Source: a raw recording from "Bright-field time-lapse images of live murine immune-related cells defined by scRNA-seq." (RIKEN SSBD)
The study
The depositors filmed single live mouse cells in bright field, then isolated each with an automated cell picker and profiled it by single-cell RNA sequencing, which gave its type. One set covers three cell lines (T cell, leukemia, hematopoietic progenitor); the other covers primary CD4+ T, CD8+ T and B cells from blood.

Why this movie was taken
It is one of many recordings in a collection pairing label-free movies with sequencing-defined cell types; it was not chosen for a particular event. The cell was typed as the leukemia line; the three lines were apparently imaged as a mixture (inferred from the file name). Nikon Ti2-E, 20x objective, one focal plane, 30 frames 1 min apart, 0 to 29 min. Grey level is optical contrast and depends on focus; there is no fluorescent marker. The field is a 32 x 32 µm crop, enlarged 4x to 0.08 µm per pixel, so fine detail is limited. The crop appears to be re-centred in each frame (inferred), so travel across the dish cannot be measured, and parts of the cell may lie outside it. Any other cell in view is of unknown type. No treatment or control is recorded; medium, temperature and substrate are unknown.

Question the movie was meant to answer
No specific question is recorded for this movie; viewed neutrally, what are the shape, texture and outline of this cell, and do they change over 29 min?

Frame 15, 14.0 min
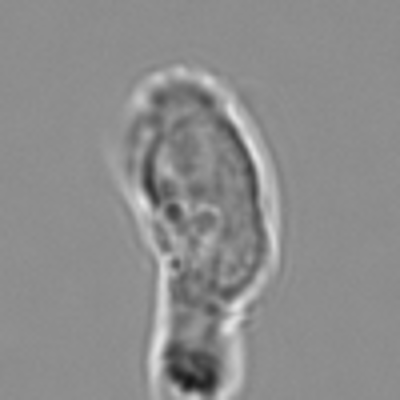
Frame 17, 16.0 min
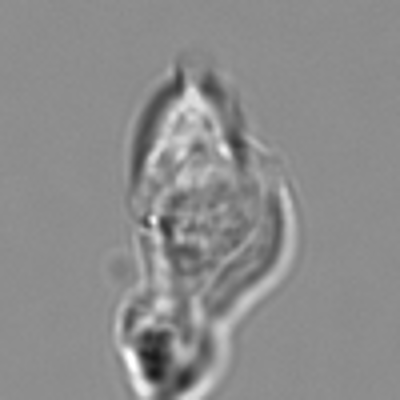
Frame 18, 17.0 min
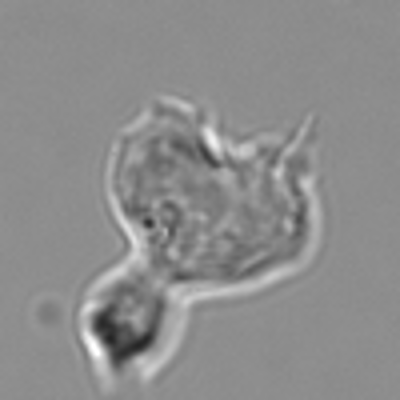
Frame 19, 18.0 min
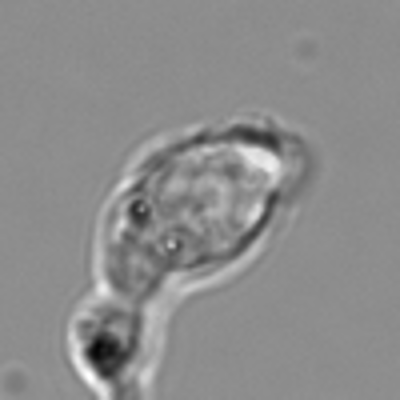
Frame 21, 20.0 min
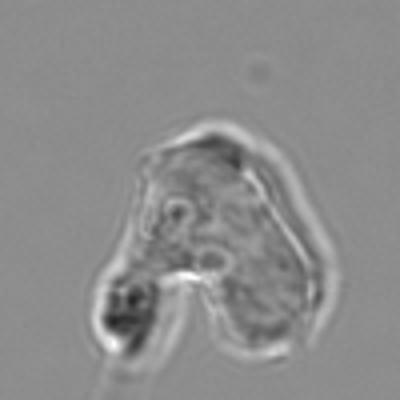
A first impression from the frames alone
Background marks suggest the knob advances several µm per minute behind the body, so migration may be measurable after all. The notes say travel cannot be measured because the crop is re-centred. Faint marks in the background may act as fiducials. At 18 and 19 min two marks keep almost the same spacing, as expected if both are fixed to the dish or optics. Measured by eye against them, the knob moves only about 1 µm from 18 to 19 min and both marks agree. It moves about 7 µm from 19 to 20 min, and roughly 4-6 µm in each of the steps 16-17 and 17-18 min if the single mark is the same one. The steps point toward the body end, and by 20 min the strand trails on the opposite side. This is direct though weak evidence for directed movement with the knob at the rear, and the step size looks uneven. Drifting debris or mistaken identity of a mark would undo it.

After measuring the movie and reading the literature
Leukemia cell crawls 88 µm, knob trailing behind
Although each frame was re-cropped around the cell, faint fixed texture in the empty background lets the frames be re-aligned, and this shows one leukemia cell moving about 88 micrometres in 29 minutes, in uneven steps, with its dark knob at the back.

What could not be tested comes first: there is no full field, no stage record and no flow or stimulus control, and whether the background texture lies on the dish or the camera stayed unresolved. The claim is about one cell in one movie.

The first reader compared the dark knob with a few faint specks and estimated uneven steps toward the body. I tested this without the specks. Empty background carries a weak fixed texture; matching it between frames gives the crop shift. All 29 of 29 steps match, with residual near 0.05 µm. Pairing with other movies gives no comparable match (ratio at most 1.24 against at least 1.74), and hiding specks and strand changes shifts by under 0.5 µm. Three of three testable specks then stand still within 0.45 µm.

The knob steps at 16-20 min are 5.7, 4.9, 0.7 and 7.2 µm, matching the reader, and a second knob definition agrees. Over 29 min the knob travels 116 µm for a net 88 µm, averaging 4 µm/min. It moves toward the body in 24 of 29 steps and in 19 of 20 longer than 2 µm; random directions with these steps would exceed 64 µm net once in a thousand.

Could processing have made this? The depositors' re-cropping hid and distorted the motion, switching between knob-centred and body-centred; registration undoes it. No averaging was used, and fourfold enlargement does not create displacement. The body is often clipped at the crop edge, so its centroid is approximate; the knob path is safer.

Against the reading: five steps go backward, one large, at 15-16 min, by about 6 µm for the knob and 9 for the body. The crop shift there is supported by skip-frame matches, but the knob is at the crop edge; recoil is a guess. Repetition is limited: large travel is reliable in 1 of 5 other movies, a progenitor; plate12_29 moves but has three weak registrations and no consistent rear pole. Two rounded cells move only 3-4 µm net, which argues against general drift but on other plates.

Biologically this looks like ordinary amoeboid crawling with a uropod-like rear. The strand lies on the path already taken; it is laterally still within 0.1 µm at 24-28 min but shifts up to 0.9 µm earlier, so a fixed retraction fibre is suggested, not shown. Motion is persistent; "directed" by a cue is untested.

Human leukemia lines crawling with a uropod are already described (PMC9763939). What is left is methodological: travel can be recovered from these crops. The source paper was not found.

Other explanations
1. Marks drift or are misidentified: 3 of 3 testable marks agree with texture within 0.45 µm; the 2 min speck was not testable. About 3%.
2. Crop artefact: the crop switches from knob-centred (1-11, 24-29 min) to body-centred (12-23 min), which distorts apparent motion; registration removes it. Under 3%.
3. Stage or whole-field drift with texture on the optics: needs 88 µm here with 3-4 µm in two rounded cells, on other plates, and marks that are also in the optics. About 3%; not directly testable.
4. Passive drag by flow: steps follow the body axis through turns and debris stays put, but no flow control. About 5%.
5. False registration: null and masking tests against it. About 1%.

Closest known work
Nearest opened: PMC9763939 (passages): live tracking of four human B-leukemia/lymphoma lines under agarose; polarised cells with uropods that migrate, vesicles in the uropod. Same: leukemia line crawling with the uropod behind. Differs: human, confined, uncropped fields, fluorescence. Left as new: the same behaviour measured for one mouse leukemia cell typed by sequencing, by re-registering a re-centred crop. That paper warns that track length overstates motility in non-migrating cells and recommends maximum distance, hence the net figure here.
PMC13503823 (opened, passages): endo-lysosomes at the T-cell uropod set speed. PMC7010256 (opened, passages): CLL polarity and uropod. PMC7349263 (opened, passages): patient B-ALL velocity. PMC6446728 (opened, passages): AML and T-ALL speed in mouse marrow.
Not opened: PMC9786993 (retraction fibres in the wake, abstract); PMC8655078 (fiducial-free bright-field registration).

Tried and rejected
High-gain view washed out. Camera versus dish by sub-pixel lock: inconclusive. Single distant strand anchor in 2-11 min: not established, line residuals up to 0.8 µm; strand fits at 1-2 min poor (13/30, 11/26 inliers); at 28-29 min its angle changes from -24 to -2.7 degrees. Strand strip correlation is higher field-fixed than knob-fixed in 13 of 14 pairs, reversed at 10-11 min (0.50 vs 0.52), but the strip contains the registered background itself, so this test does not isolate the strand and is not used. Step periodicity: nothing interpretable in 29 steps. plate12_29 as a second knob-at-rear example: dropped, weak registration and mixed directions.

